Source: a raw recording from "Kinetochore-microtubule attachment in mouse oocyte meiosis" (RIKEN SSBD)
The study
The authors ask how the stability of kinetochore-microtubule attachments is regulated over time and space during meiosis I in mouse oocytes, including the roles of Aurora B/C kinases, chromosome (bivalent) stretching and kinetochore phosphorylation.

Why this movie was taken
It is one of a collection following kinetochores and chromosomes in live oocytes, with the Aurora B/C inhibitor AZD1152 added 3 h after nuclear envelope breakdown. The file name contains "AZD", but the set may include untreated controls, so treatment of this oocyte is not certain. It is one of two recordings of the session, probably consecutive parts; the stage at the first frame and the frame of drug addition are not recorded. Left: confocal fluorescence, maximum projection of 17 planes 1.5 µm apart; green, mEGFP-CENP-C (kinetochores); magenta, H2B-mCherry (chromosomes). Right: transmitted light, middle plane only. There are 150 frames about 5.14 min apart (0 to 766.5 min from the start of the file); 0.119 µm per pixel, field 30 µm. Three frames are missing (black). Whole-field jumps are probably re-centring. Images are smoothed, with fixed contrast and uncorrected bleaching; projection hides depth, and microtubules are not labelled.

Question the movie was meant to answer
How do the positions and arrangement of kinetochores and chromosomes change over time in an oocyte from the Aurora B/C inhibitor set?

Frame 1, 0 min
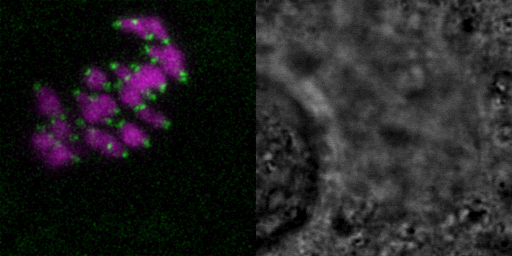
This is a mouse oocyte in meiosis I, whose 20 bivalents, each a pair of homologous chromosomes joined by crossovers and cohesion, must be pulled apart on a spindle built without centrosomes. Each homologue's two sister kinetochores normally act together and face one pole, so a correctly attached bivalent is stretched between its two kinetochore pairs. Work in mouse oocytes indicates that Aurora B/C kinases phosphorylate kinetochores and destabilise their microtubule attachments, allowing errors to be corrected, and that attachments stabilise gradually as phosphorylation falls at stretched kinetochores. Inhibiting the kinases with AZD1152 would test whether that phosphorylation keeps attachments unstable, although treatment of this oocyte is not certain.

The oocyte appears to be in prometaphase I: its H2B-labelled chromosomes are condensed and separately visible, with no sign of a nucleus around them. They form a broad, curved belt rather than a tight plate. Several bivalents carry CENP-C at opposite ends, sometimes as close doublets that are probably sister kinetochores, and many lie roughly across the belt, suggesting that bipolar orientation has begun. Others overlap or point elsewhere, so alignment looks incomplete. Microtubules are unlabelled, so attachment and tension are inferred, and the projection may merge chromosomes lying at different depths.

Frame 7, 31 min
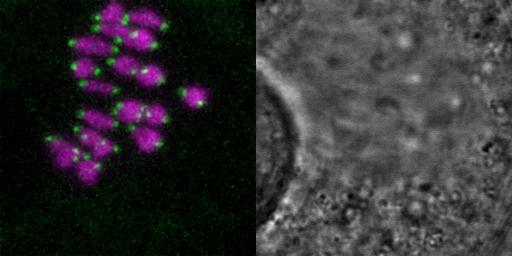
The bivalents are settling onto one shared spindle axis, so prometaphase I continues with more of them apparently bioriented. From about 15 min, crowded groups resolve into separate, nearly parallel bivalents, many with CENP-C at opposite ends. Several are elongated between these kinetochores, as expected if homologues are pulled toward opposite poles while crossovers and cohesion hold them together. Their common axis and the belt turn together, which probably reflects rotation of the spindle or whole oocyte.

Alignment is still incomplete: bivalents remain staggered along the axis instead of forming a tight plate. One lies at the belt's edge at 26 min and is several micrometres outside it, toward one presumed pole, by 31 min. It is compact but still has CENP-C on both sides, so its homologues have not visibly separated. Unbalanced pulling or an incorrect attachment could displace it, but prometaphase bivalents can also make such excursions, so this alone does not show Aurora B/C inhibition.

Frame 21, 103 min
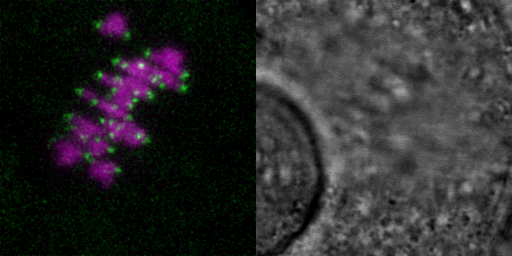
The spindle is still gathering bivalents in prometaphase I, and the one stranded near a presumed pole has apparently been brought back. It lies farthest out at 36-41 min, about 10 µm poleward of the belt's centre, and is still 8-10 µm out at 57-62 min. By 82 min it is only about 5 µm out; it touches the belt at 87 min but stands just outside it again until 98 min. By 103 min no separate bivalent remains there, so it has probably joined the crowded belt. From 57 min its CENP-C signals flank it roughly along the shared axis, suggesting that its kinetochores faced opposite poles before it finished congressing. Its return fits rebalanced pulling, perhaps after attachment correction, and argues against a permanently locked error.

The rest of the belt is more compact but still ragged. Bivalents trailing toward the opposite pole at 57 min are drawn closer, while another bivalent becomes isolated. It sits past the belt's end from about 77 min, and by 103 min, as the belt turns, it lies about 7 µm toward the opposite pole, with CENP-C still on both sides. So one stray is recovered as another is displaced, as expected if pulling on the two kinetochore pairs is still uneven. No homologues have visibly separated, so anaphase has not begun.

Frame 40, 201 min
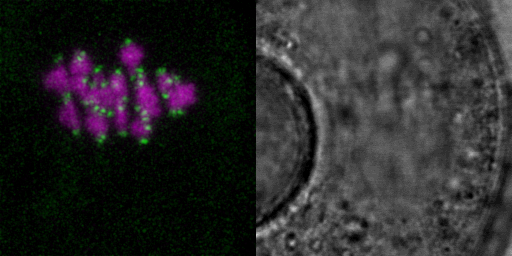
The bivalents stay bioriented on a shared axis but have not tightened into a metaphase plate by 201 min, so the oocyte still looks like late prometaphase I. The bivalent displaced at 103 min reaches the belt by about 118 min, but at 123-129 min it lies in line with a bivalent at the belt's end, poleward of it, so it has rejoined the spindle's axis without reaching the equator. The belt and the bivalents' common axis then turn together, mostly by 154 min, again suggesting rotation of the spindle or oocyte.

Alignment along that axis does not improve. By 201 min the bivalents form staggered tiers, with CENP-C lying inside the mass as well as at its poleward edges. Tier members that can be resolved carry CENP-C at both ends, so these are probably whole, offset bivalents, not homologues separating in anaphase. From about 165 min one compact bivalent sits just poleward of the rest, and it stays there.

Unequal or shifting pulling on the two kinetochore pairs could produce this stagger, as in ordinary prometaphase oscillation. Overstabilised attachments under Aurora B/C inhibition are less likely. Two other oocytes of this session lose bivalent stretch and gain CENP-C over whole chromosomes within about 60-100 min of the start. Here the bivalents stay stretched and CENP-C stays in foci, so this oocyte may be untreated or barely affected.

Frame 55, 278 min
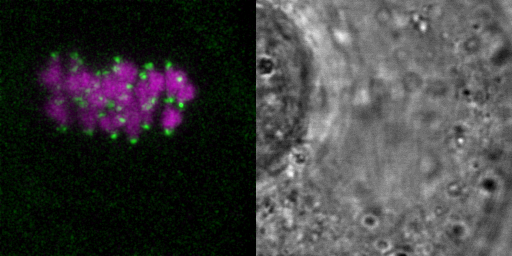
The bivalents briefly gather near the spindle equator and then spread again, so the oocyte reaches a plate-like arrangement but does not hold it. The belt narrows from about 12 µm between its outermost CENP-C signals at 201 min to about 9 µm at 237 min. The bivalent that stood poleward until 206 min is no longer separate at 211 min, just as another, at the belt's end, becomes displaced toward the same pole; this second one has joined the belt by 231-237 min. By 252 min bivalents are displaced toward both poles and the belt is about 12 µm deep again; at 278 min, at about 10 µm, it has only partly recovered.

At 252 min, and again from 268 min, another compact bivalent stands out on the opposite poleward side, with CENP-C facing both poles, so its homologues have not separated. These exchanges suggest shifting pulling forces on bioriented bivalents, each drawn off the equator and back in turn. Attached microtubules can lengthen and shorten without detaching, so the movements do not show whether Aurora B/C-dependent turnover persists. Anaphase has not begun.

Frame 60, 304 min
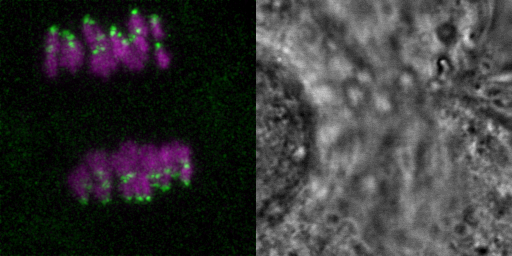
The homologues separate, so the oocyte has entered anaphase I. Until 298 min they are joined in one belt, which tightens somewhat by 293 min. At 298 min several bivalents look elongated, with CENP-C at narrow poleward tips, suggesting strong pulling just before or at release. By 304 min two chromosome groups are separated by about 8 µm, with CENP-C mostly leading and the arms trailing. In other work, APC/C activation frees separase to cleave Rec8 cohesin along the arms, while shugoshin-PP2A protects centromeric cohesin and keeps sisters paired.

The opposing kinetochores, previously about 8 µm apart, are now roughly 17 µm apart. Kinetochore-fibre shortening and spindle elongation could both contribute. The off-centre bivalent at the belt's edge probably supplied the homologue trailing slightly in one group. No chromosome remains between them, so segregation looks grossly clean, although exact balance cannot be judged in projection. If AZD1152 was present, it did not block separation, but it could have weakened the checkpoint.

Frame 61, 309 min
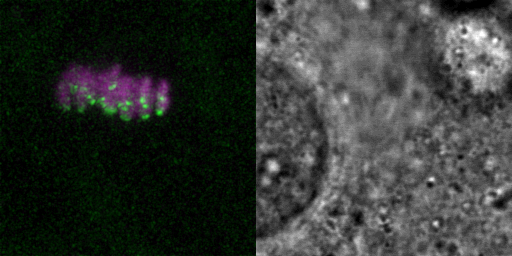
One homologue set stays together as it moves through anaphase I, and CENP-C begins to spread over its chromosomes. CENP-C foci still lead on one side and the arms trail on the other, as expected if kinetochore fibres are still pulling or holding this set toward its pole. A fainter CENP-C signal now covers the arms too, nearly three times stronger than at 304 min although H2B brightness hardly changes. This suggests that CENP-C protein is binding chromatin outside centromeres as the cell leaves metaphase; falling CDK1 activity is a plausible trigger, but nothing here reports it.

The kinetochores face the same way as in the group on that side at 304 min, so this is most likely that set, now at a different tilt. The transmitted-light view has changed too, so its apparent backward jump is probably re-centring. Its partner would then lie outside the field and has not disappeared, although further separation cannot be measured.

The chromosomes stay condensed, with several still resolvable at the edge. Some CENP-C signals are close doublets, fitting sister kinetochores that remain paired, as protected centromeric cohesin would allow. Nothing shows cytokinesis yet, or whether this set will stay in the egg or enter the polar body.

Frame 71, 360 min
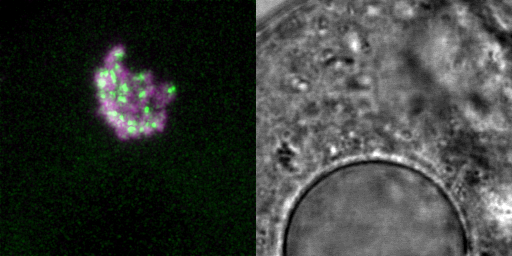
The retained homologue set passes from anaphase I into a compact cluster coated with CENP-C, probably on its way to meiosis II without rebuilding a nucleus. From 314 min CENP-C covers whole chromosomes as well as brighter kinetochore foci. The chromosome-wide signal peaks near 320-330 min at more than ten times its level before anaphase, while H2B less than doubles, so neither compaction nor depth explains most of it. CENP-C normally marks centromeres, so much of this tagged protein probably binds chromatin more loosely while CDK1 activity is low; this is a guess. Mouse oocytes go from meiosis I into meiosis II without an interphase and keep their chromosomes condensed [PMC4418673].

The set shortens from about 13 to 11 µm by 319 min and bows into an arc, with the brightest CENP-C on its convex, leading side until 324 min. This fits kinetochore fibres gathering the kinetochores near a pole. From 334 min the set rounds up and CENP-C foci spread across it. By 360 min chromosomes project from its edge with CENP-C near their tips, suggesting renewed pulling by a reforming spindle, and the coat has begun to fade. Tilting toward an end-on view could explain much of the rounding, so prometaphase II is not certain.

A boundary near the chromosomes may be the polar-body cleft, but cytokinesis is unresolved. The surrounding granular cytoplasm, beside what is probably an injection oil droplet, suggests this is the egg's set.

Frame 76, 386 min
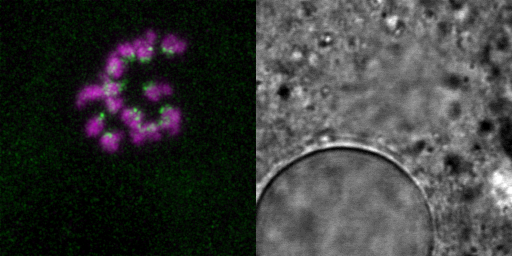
The retained chromosomes probably enter prometaphase II: they shed their coat of CENP-C while a reforming spindle opens their cluster. From 360 to 376 min the chromosome-wide CENP-C signal falls to less than a third, and by 386 min it is mostly confined to kinetochore foci again, which also dim to about their level before anaphase. H2B fades by only about 15%, so bleaching or depth cannot explain it. CENP-C probably leaves the arms as CDK1 activity returns, though activity is not measured here.

CENP-C foci shift toward the inner side from 365 to 370 min, a cavity appears by 376 min, and by 386 min the chromosomes form a gapped ring with kinetochores mostly facing inward and arms outward. The set widens from about 11 to 14 µm. In mouse oocytes, microtubules nucleated near chromatin can push chromosomes onto a spindle's surface while kinetochores engage it. Here the smoother, organelle-poor cytoplasm around the ring fits such a spindle, seen roughly end-on.

Several chromosomes now look forked, with CENP-C near the junction, as expected for sister chromatids whose arms lost cohesin in anaphase I but whose centromeres remain joined.

The possible polar-body cleft is no longer clear; it may have moved out of the focal plane or regressed, so cytokinesis remains unresolved.

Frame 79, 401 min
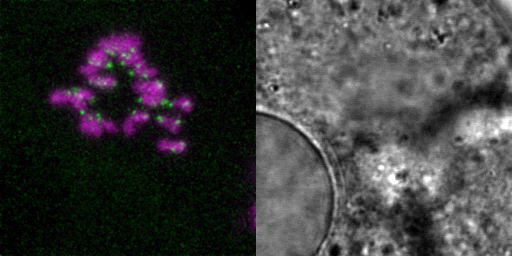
The retained chromosomes are still being rearranged in what is probably early prometaphase II, with no metaphase plate yet. The gapped ring breaks into roughly three tiers by 396 min, and by 401 min a smaller cavity reappears with many CENP-C foci facing it. The set widens to about 17 µm, and a few chromosomes on the side nearest the boundary lie apart from the rest. Spindle microtubules pushing arms outward while capturing kinetochores could produce this, but the oil droplet and nearby boundary also turn around the chromosomes. Rotation of the oocyte therefore probably changes our view of the spindle and explains part of the reshaping.

That turn brings H2B signal into the field edge, about 20 µm away and across the boundary. This is probably the partner homologue set, supporting the earlier view that it lay out of frame. The boundary is clearly visible again, making a polar-body cleft more likely than a regressed one, although one focal plane cannot show complete cytokinesis.

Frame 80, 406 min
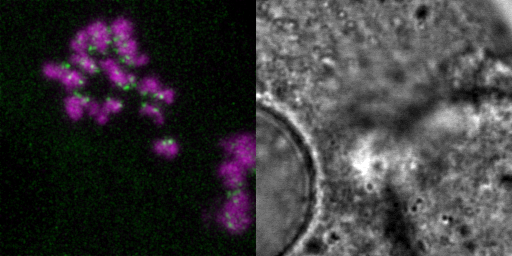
The retained chromosomes are still being sorted in probable prometaphase II, and one has become clearly isolated. It was at the set's edge at 401 min. The other chromosomes have now shifted away while it hardly moved, leaving it roughly 4 µm from its nearest neighbours. Its paired CENP-C foci face the main set, so sister kinetochores may still be together and perhaps engaged by microtubules from that side. The main set has partly filled its cavity, with CENP-C spread among short tiers instead of lining one plate.

More of the partner homologue set is now in view, strengthening its identification. It remains condensed but is more tightly massed, in two lobes with CENP-C between and within them. The droplet and boundary also move, so continued turning or drifting of the oocyte probably explains its approach.

The isolated chromosome overlies the region of the cleft. It could lie on either side, because the chromosomes are projected but the boundary is seen in only one plane.

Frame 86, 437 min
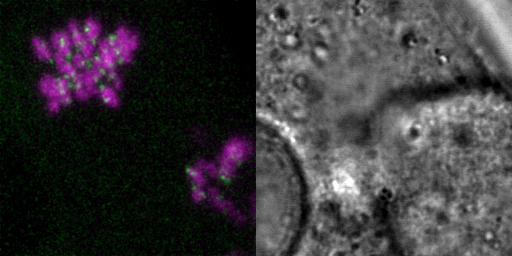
The retained chromosomes draw the isolated one back in as probable prometaphase II continues. By 412 min it is elongated, with CENP-C at the end facing the main set. It approaches kinetochore-first by 422 min, reaches the set's edge at 427 min and is no longer separate by 432 min. This fits a kinetochore pulled along spindle microtubules, so its isolation was temporary and it probably lay on this side of the cleft.

The main set fills its central cavity and gathers into a slanted, belt-like group by 432 min, but by 437 min it is again tiered, with CENP-C scattered through it. Congression and a changing view could both contribute, and no stable metaphase II plate has formed.

The partner set opens from compact lobes into a branching group with trailing H2B strands, some with CENP-C near their tips. Microtubule pulling or early deterioration could cause this. The cleft sharpens on both sides, but a gap remains between them in this plane, so complete cytokinesis is still unproven.

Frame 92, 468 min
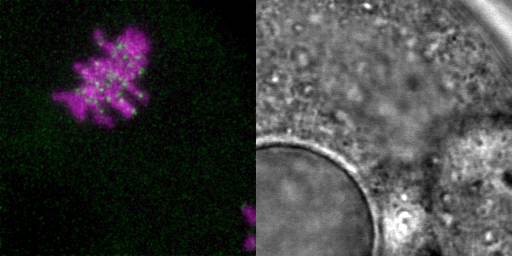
The retained chromosomes congress into their clearest belt since anaphase I, which favours late prometaphase II, although it is not yet a tight metaphase plate. The set stays broad, roughly 11-13 µm across, until 448 min, then gathers rapidly. By 458 min it is about 13 µm long but only about 7 µm wide, with CENP-C concentrated along its middle and arms projecting outward. This fits sister kinetochores pulled toward a shared spindle equator. The droplet and cleft also shift, so turning of the oocyte could be exposing the spindle more from the side.

The belt keeps its orientation to 468 min but loosens slightly. On the side toward the cleft, several rod-like chromosomes carry CENP-C at their outer tips with arms trailing inward, suggesting poleward pulling that is not yet balanced. Sister chromatids have not separated into two groups.

The partner set stays condensed but mostly leaves the field. The cleft looks more continuous in this plane, though complete cytokinesis remains unproven.

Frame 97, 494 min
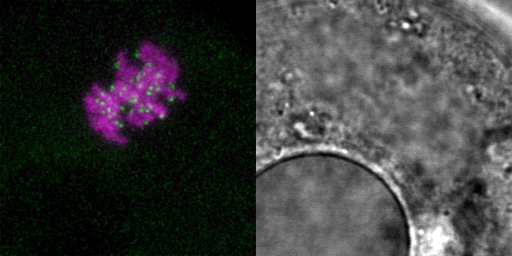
The retained chromosomes keep their belt but do not tighten it into a stable metaphase II plate, so late prometaphase II remains the best reading. Up to 484 min the belt's middle is narrow, while rod-like chromosomes project from it, mainly toward the cleft but also on the opposite side. Several carry CENP-C at their outer tips, which fits kinetochores pulled poleward while other chromosomes are held nearer the equator.

By 489 min these projections shorten, and by 494 min the set is broader and blunter, with CENP-C scattered through it and small gaps between chromosomes. Renewed congression probably draws the outlying chromosomes in, but a slight tilt of the spindle could also hide them. The sisters have not separated into two groups, so anaphase II has not begun.

The chromosomes, droplet and cleft shift together, so drift, not segregation, carries the partner set out of view. The cleft persists, but its completeness is still unclear.

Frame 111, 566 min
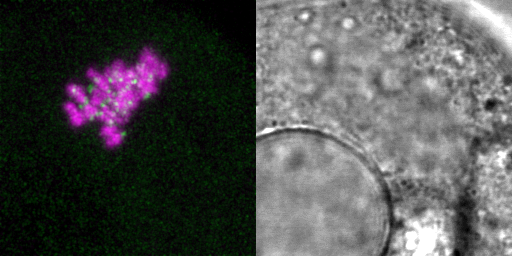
The oocyte holds its chromosomes in a loose meiosis II belt, with no sign of anaphase II about 260 min after homologue separation. By 520 min many arms project from both sides of the belt, while much CENP-C lies nearer its middle. This fits sister kinetochores balanced near a spindle equator, and supports late prometaphase II or a poorly ordered metaphase II. Mouse eggs normally arrest in metaphase II, when Emi2 restrains APC/C, so the lack of sister separation is expected.

The belt is still unstable. A block of chromosomes at one end is partly set off from the rest at 525-530 min and closes up again by 535 min; it keeps its full thickness and has no partner group, so this is not sister separation. Gaps reopen between chromosomes at the other end by 550 min. From 561 min one chromosome, or a small overlapping group, projects from the side facing the oil droplet, with CENP-C nearby, and it stands out farther at 566 min. Unbalanced pulling on its sister kinetochores could displace it.

The polar-body cleft persists as a dark boundary. The partner set only briefly reaches the field edge, consistent with drift rather than chromosome movement, and complete cytokinesis remains unproven.

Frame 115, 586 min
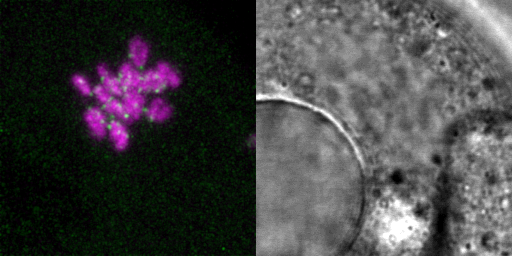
The retained chromosomes open from a belt into a rosette, still without separating into two sister groups, so the oocyte remains in meiosis II before anaphase. The chromosome projecting toward the droplet at 566 min is drawn closer by 571 min, and the set becomes more compact. By 576 min arms splay from it again, and by 586 min separate chromosomes radiate on nearly all sides, making the set roughly 13 µm across in both directions. Several peripheral chromosomes carry CENP-C on their inward-facing ends, with arms outward.

This arrangement fits sister kinetochores held by spindle microtubules while polar forces push arms outward. The spindle has probably tilted toward an end-on view, as droplet and cleft shift too, but real loosening of the plate could contribute.

The cleft now curves around the neighbouring granular compartment, and faint H2B signal at the field edge lies within it. This strengthens its identification as the polar body holding the partner set, though one plane cannot prove complete abscission.

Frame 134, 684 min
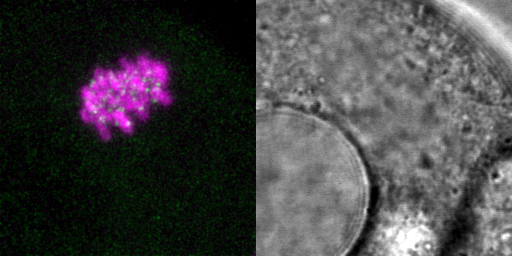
The retained chromosomes leave the rosette and regather into a belt, holding late prometaphase II or a loosely ordered metaphase II. By 592 min they already form an elongated group about 13 µm by 7 µm, so the rosette was brief, whether it came from spindle tilt or real loosening.

The belt then loosens and tightens repeatedly. Between 617 and 653 min rod-like chromosomes lie roughly parallel across it, with arms projecting from both sides and much CENP-C nearer its middle, as expected for sister kinetochores balanced near a spindle equator. It broadens to about 9 µm at 628-633 min, and small cavities bordered by CENP-C open inside it at 643 min and again at 664-674 min. These look like a mild return of the ring-like arrangement seen at the start of meiosis II, so the spindle is probably tilted or the chromosomes are still shifting around its surface. At 638 min one chromosome protrudes toward the polar body side, but it no longer stands apart by 669 min.

By 684 min the set is shorter and more tightly packed, about 12 µm by 7 µm, probably because kinetochore pulling has drawn chromosomes inward. However, CENP-C is spread throughout instead of along one line, so alignment is still imperfect or the spindle is oblique. The sisters remain in one group about 380 min after anaphase I, consistent with continued meiosis II arrest.

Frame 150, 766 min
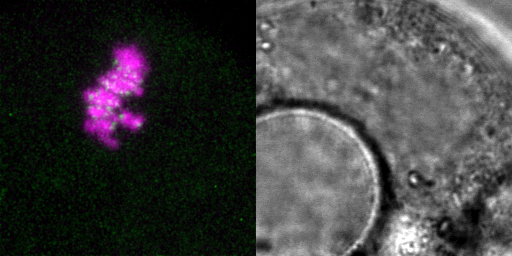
The retained chromosomes narrow into a slanted belt by the last frame, so the oocyte ends the recording in late prometaphase II or a poorly ordered metaphase II. They first broaden to about 11 µm in both directions at 689 min, with CENP-C in several tiers. They then gather into a belt about 12 µm by 6 µm at 720 min, loosen to about 7 µm wide at 725-746 min, and thin to about 6 µm again by 761-766 min, while the long axis turns by some 20 degrees. Congression probably contributes, but turning of the spindle toward a side view could account for much of this.

One chromosome, or a small group, projects by 751 min and stands farther out by 766 min, on the side away from the droplet. CENP-C lies at its outer tip and near its base. The outer focus fits a kinetochore pulled toward one pole through the smooth, organelle-poor cytoplasm, a likely spindle region, but which foci are its own cannot be told in projection.

No sister groups have separated about 460 min after anaphase I, consistent with meiosis II arrest. The misalignment resembles ordinary instability more than strong Aurora B/C inhibition: in two other oocytes of this session the chromosomes end widely scattered in one cell.

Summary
In meiosis I, microtubules pull the two kinetochore pairs of each bivalent toward opposite poles, while crossovers and cohesion hold the homologues together. From 0 to 298 min this oocyte's bivalents stayed stretched on a shared spindle axis but staggered. Individual bivalents were displaced toward one pole or the other and recovered in turn; the first had apparently rejoined the belt by 103 min. The belt narrowed at 237 min, spread by 252 min and tightened again by 293 min.

By 304 min the homologues had separated cleanly at this resolution, kinetochores leading. This fits separase cleaving arm cohesin, as known from other work. From 309 min CENP-C spread over whole chromosomes, peaked near 320-330 min at more than ten times its earlier level, and retreated to kinetochores by about 386 min. Over that period the retained set clustered without visible nuclear re-formation and then opened into a ring, with forked chromosomes suggesting sisters joined at their centromeres. It then probably stayed in prometaphase II or a poorly ordered metaphase II. An isolated chromosome returned between 406 and 432 min, and the set alternated between belt and rosette until 766 min. Sister groups never separated, consistent with meiosis II arrest. The other set probably entered a polar body.

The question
The movie answers partly. It shows the positional sequence well: CENP-C mostly flanks whole bivalents in a loose belt (0–298 min), leads two separating groups (304 min), coats one clustered set (314–365 min), faces into a ring (386–401 min), then lies within changing belts and rosettes (458–766 min). The frames at 237, 252 and 278 min show that alignment fluctuates, and those at 406–432 min show that a stray chromosome can be recovered.

It probably does not show Aurora B/C inhibition. In two other oocytes of the session the bivalents shorten and gain chromosome-wide CENP-C within about 60–100 min of the start. They attempt division early, near 130–170 min, without clean separation, and apparently do not keep a polar body. Retracted polar bodies are known from AZD1152 treatment [PMC3937256]. This oocyte did none of these things, so it may be an untreated control or one in which the drug barely acted. Its treatment is not recorded, and microtubules and phosphorylation are unlabelled. Projection, oocyte rotation and re-centring also limit measurements of position, stretch and plate width.

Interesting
1. Homologues separated at 304 min although the bivalents had never held a tight plate. The checkpoint probably accepts attached but offset bivalents; other work finds meiosis I little affected by a few misaligned ones [PMC3898714]. I am confident of the sequence, not the cause. Imaging Mad2 and securin with and without AZD1152 would test this.

2. CENP-C coated whole chromosomes for about an hour between the divisions and then left them. Confidence is high, because H2B changed far less; the link to low CDK1 activity is a guess, and the added tagged protein may exaggerate it. A CDK1 activity sensor, and staining of endogenous CENP-C, would test this.

3. The meiosis II chromosomes were still loosely arranged about 460 min after anaphase I. An unstable spindle, imaging stress or the nearby oil droplet could contribute. Confidence that this is a real defect is moderate, because tilt alters apparent width. Untreated, drug-washout and uninjected oocytes, compared in 3D at low light dose with a spindle marker, would help distinguish these causes.

